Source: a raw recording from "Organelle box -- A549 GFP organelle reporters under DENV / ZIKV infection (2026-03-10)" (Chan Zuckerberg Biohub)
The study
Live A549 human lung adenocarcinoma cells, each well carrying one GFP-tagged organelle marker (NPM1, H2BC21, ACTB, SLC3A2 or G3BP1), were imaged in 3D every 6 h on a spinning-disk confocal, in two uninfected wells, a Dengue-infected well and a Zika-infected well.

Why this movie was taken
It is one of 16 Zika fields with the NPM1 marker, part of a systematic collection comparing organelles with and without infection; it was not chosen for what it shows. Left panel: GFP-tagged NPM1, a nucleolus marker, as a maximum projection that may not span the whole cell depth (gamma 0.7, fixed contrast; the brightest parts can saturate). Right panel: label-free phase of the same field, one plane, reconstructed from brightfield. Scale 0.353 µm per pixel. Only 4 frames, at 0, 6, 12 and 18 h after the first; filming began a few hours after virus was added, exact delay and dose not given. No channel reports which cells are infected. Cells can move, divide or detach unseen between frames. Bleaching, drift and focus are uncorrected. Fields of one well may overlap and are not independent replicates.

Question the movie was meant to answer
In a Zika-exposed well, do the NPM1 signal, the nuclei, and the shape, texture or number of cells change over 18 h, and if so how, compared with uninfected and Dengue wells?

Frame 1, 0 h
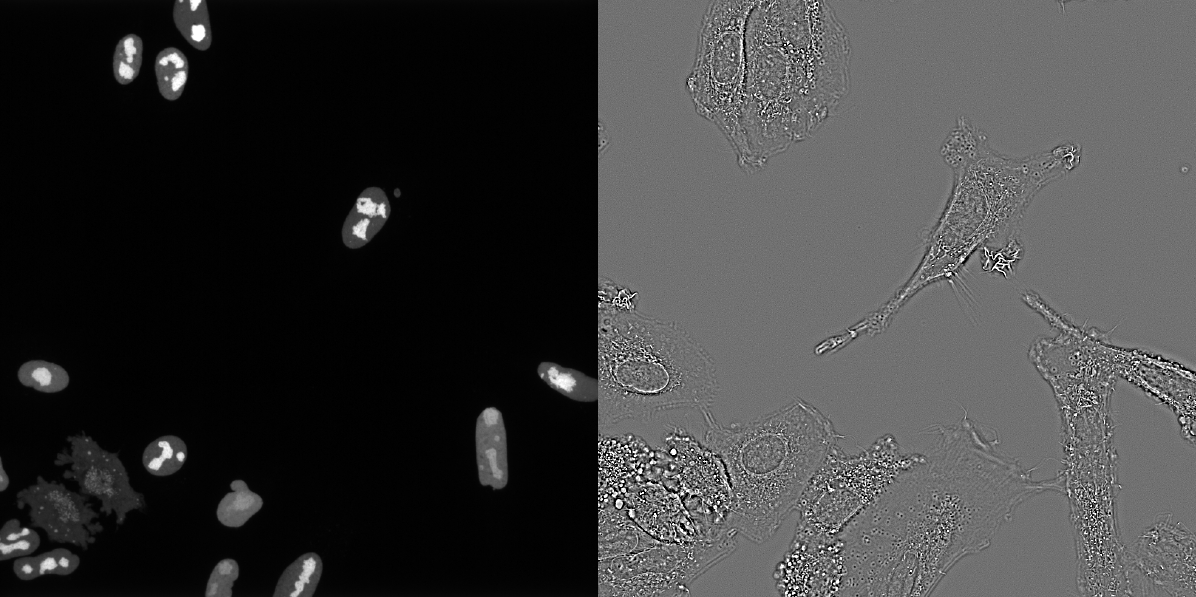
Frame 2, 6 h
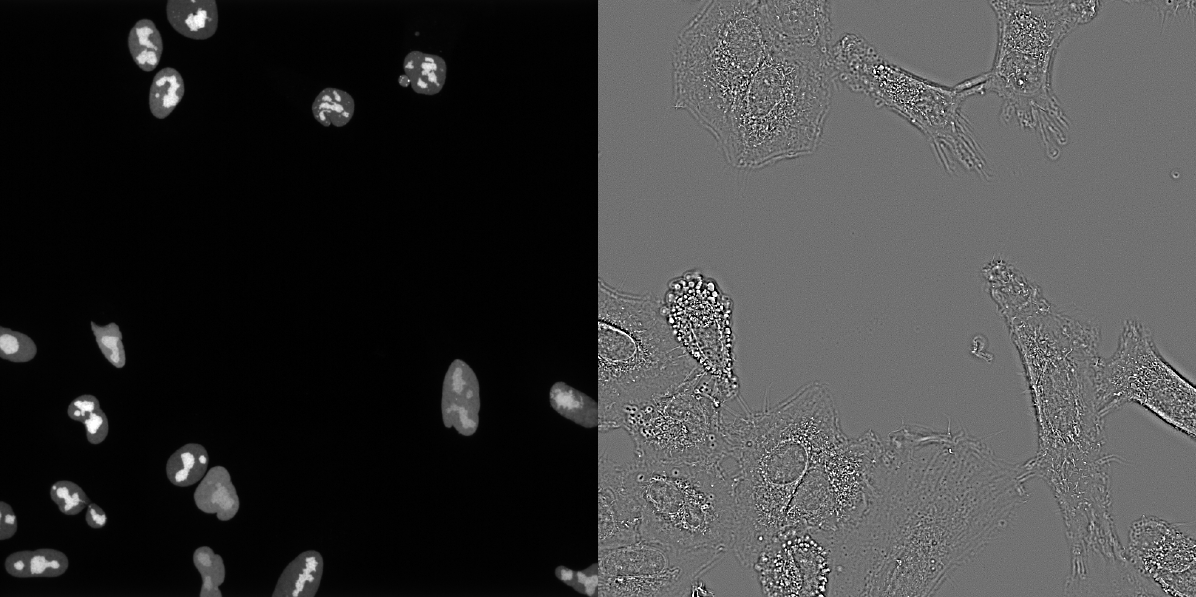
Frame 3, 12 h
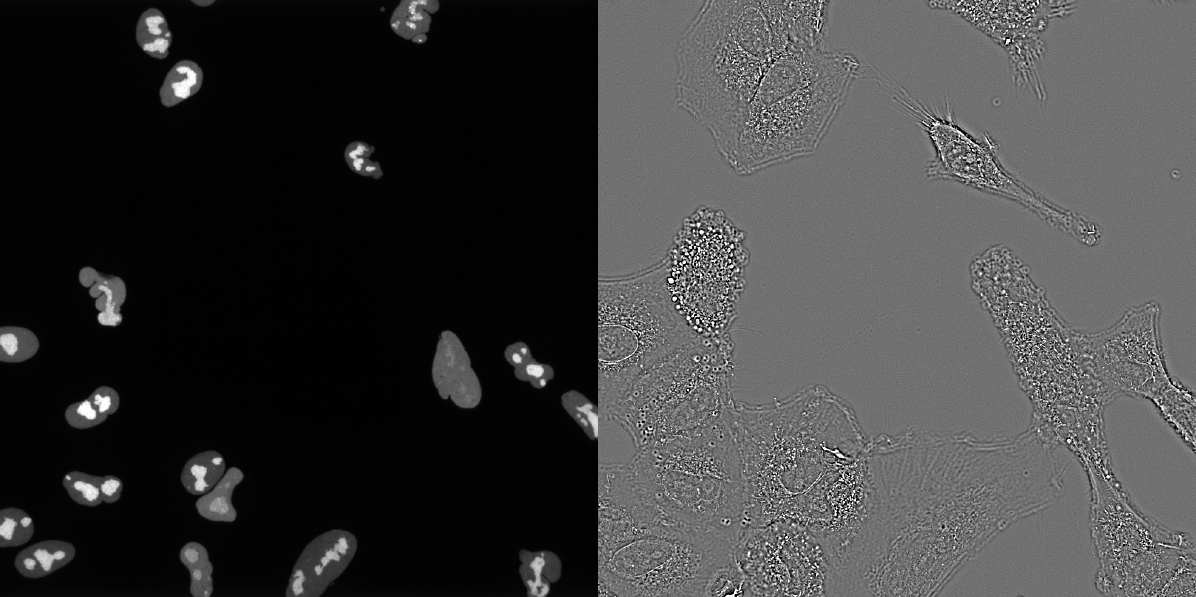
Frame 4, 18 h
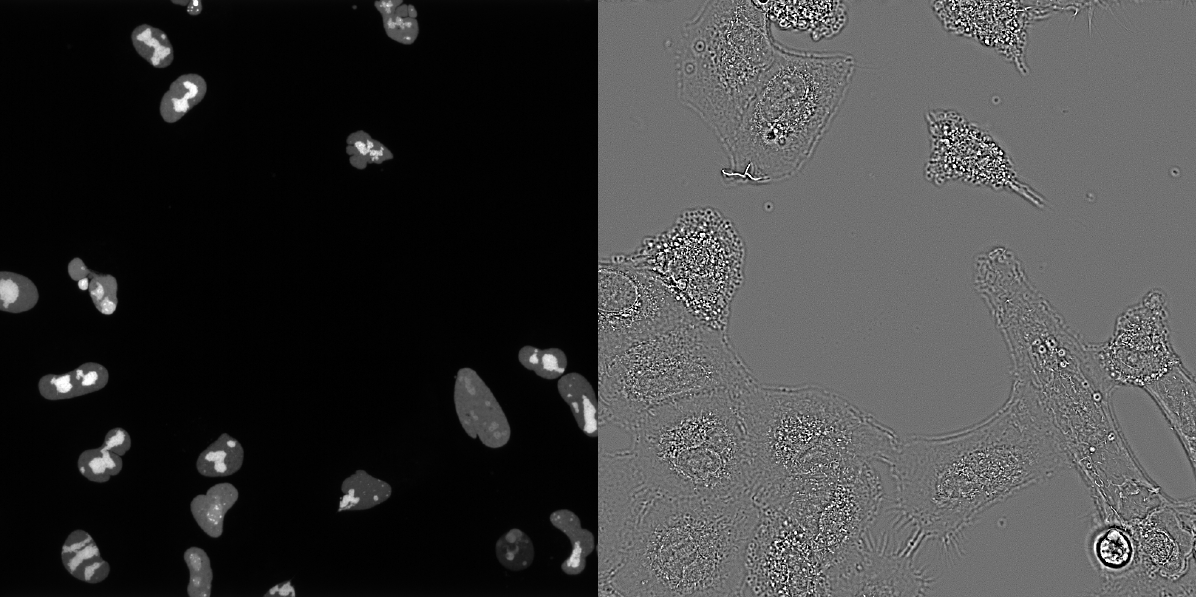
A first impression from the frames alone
Nucleolar material is pushed into a pinched-off nuclear body during progressive nuclear lobing. Seen: the nucleus is pointed at 6 h and many-lobed at 12 h, with NPM1 in a strap ending in a knob. At 18 h a nearly detached lobe lacks a nucleolus, a small NPM1-dense body lies beside it, and the main part holds grainy NPM1. Inference: the nucleolus is being partitioned unevenly, with one piece almost filling its own bleb. This would give interphase formation of a nucleolus-rich micronucleus, without mitosis. The cell stays attached and re-spreads slightly, so simple apoptosis fits poorly, though slow death remains possible.

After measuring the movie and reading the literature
A lobed nucleus with nucleolus filling one bleb
In one cell followed for 12 hours the nucleus became deeply lobed and its single nucleolus ended as three clumps, one of them filling a small round bulge, but the flattened image shows no gap between that bulge and the neighbouring lobe, so a detached piece is not shown.

This is one cell in three frames, and the decisive tests (z-stack, DNA, lamin, caspase, viral antigen, shorter intervals) cannot be run on these files. The pinching-off claim is not shown.

What is seen: a contracted, granular cell has a pointed nucleus with one nucleolus at 6 h. At 12 h the nucleus is lobed and the nucleolus is a strap ending in a knob. At 18 h there are three NPM1-dense pieces, one a round body about 3.6 µm across holding 24% of the dense signal. Dense signal is nearly unchanged from 12 to 18 h (-5%) and the nucleolus/nucleoplasm ratio does not fall, so the material looks rearranged, not dissolved. Dense and total signal rose by 52% and 59% from 6 to 12 h while the nucleus spread in projection, so conservation cannot be claimed for that interval.

Is the body detached? Between body and upper-left lobe the best path stays at 26, nucleoplasm level. Creases between lobes of the same nucleus at 12 h fall to 12 and 6, so the measurement can find a boundary. Simulated blur makes a gap of about 0.5 µm or more unlikely. A narrower gap, or overlap in depth, would escape it: the maximum projection could make separate objects look joined, or folds of one nucleus look like separate bodies. Against continuity, the lobe and body together meet the main part only weakly (19.5 and 13.5), and a bright phase rim encircles the body.

Lobed nuclei are common: irregular nuclei occur in 5 of 5 other movies, and at 18 h the main field (0.23) matches uninfected fields (0.24, 0.21). A granular, lobed cell is present without virus. Nearly detached lobes with their own nucleolar pieces were seen by eye in 2 of 5 movies, ZIKV_14 and DENV_14, and in 0 of 2 uninfected. These numbers are too small, and the detector too unspecific, to link it to infection.

The best reading is lobing that deforms, splits and traps nucleolar material within a still connected nucleus (about 55%). Early death (about 22%) and true separation (about 12%) stay open. Cause, force and virus role are untested.

There is no source paper. The nearest opened work, PMC3206950, reports interphase budding into micronuclei on stalks; PMC13761373 reports long-lived interphase blebs. Uneven sharing of a nucleolus between lobes is what would be left as new, after a limited search. Zika-linked loss of nucleolar NPM1 (PMC5709411) does not match this cell. The archive's own z-stack is the first test.

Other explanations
1. Nucleolus-rich piece truly separated in interphase: about 12%. For: round outline, phase rim, weak link to the main part. Against: no resolvable gap to the lobe. Needs DNA, lamin and z; none available.
2. Slow or early death with nuclear fragmentation: about 22%. For: granular contracted cell, grainy NPM1, brighter body, dying cells in infected fields such as (513,547) at 18 h. Against: attached at 18 h, nuclear GFP -9% from 12 to 18 h, nucleolar contrast kept; a granular lobed cell also occurs in uninfected1_7. No caspase data, so open.
3. Lobing inherited from a division before 6 h: about 6%. For: unknown history, lobed daughters in uninfected2_10. Against: lobing increases from 6 to 12 h and no second daughter beside it; 6 h gaps leave room.
4. Overlap of two cells, or a cytoplasmic NPM1 aggregate lying over the nucleus: about 5%. No z data; dense signal nearly conserved from 12 to 18 h argues against.
5. Saturation or display scaling: rejected (0-5 saturated pixels, fixed contrast).

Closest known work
Nearest: PMC3206950 (opened, selected passages). Same: nuclear budding in interphase seen by time-lapse, stalk to the nucleus, not tied to apoptosis after serum. Different: COLO 320DM cells, DNA and lamin B1 readout, minutes, coupled to plasma-membrane blebs; no nucleolus in the passages read.
PMC13761373 (opened in part): blebs form in interphase, typically within 12 h of mitosis, last hours and often rupture, in MEF and HT1080. Different: NLS-GFP; the search word 'nucleol' gave no passage.
PMC5709411 (opened at passages): Zika lowers nucleolar NPM1 by about 40% in rat neuroprogenitors. Different: in this cell the ratio does not fall.
PMC5705821 (abstract only): lamin B2 knockdown disrupts nucleolar shape.
Left as new, if real: the nucleolus being shared unevenly between lobes and filling one. Not found in ten abstract-level searches; two further searches on nucleoli in micronuclei and lobed nuclei were refused because the limit was reached, so novelty is weakly tested.

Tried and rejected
Watershed search for dense pieces missed the 18 h body, so its lack of hits elsewhere is not used. Fraction of a dense component's surroundings that is background found the body (0.52): above 0.5 in 5 of 92 components in main, 1 of 140 ZIKV_14, 2 of 123 ZIKV_6, 1 of 133 DENV_14, 0 of 221 uninfected. Many hits are low-contrast, dying or mitotic cells, and components repeat over frames, so no infected-control difference is claimed. Solidity below 0.90 at 18 h: 0.23 main, 0.44 ZIKV_14, 0.25 ZIKV_6, 0.35 DENV_14, 0.24 and 0.21 uninfected (13-25 nuclei each): overlapping, one well each for the viruses. My earlier statement that body and main part are divided by only a shallow dip was incomplete: the dip is 3 to 20 depending on the line.

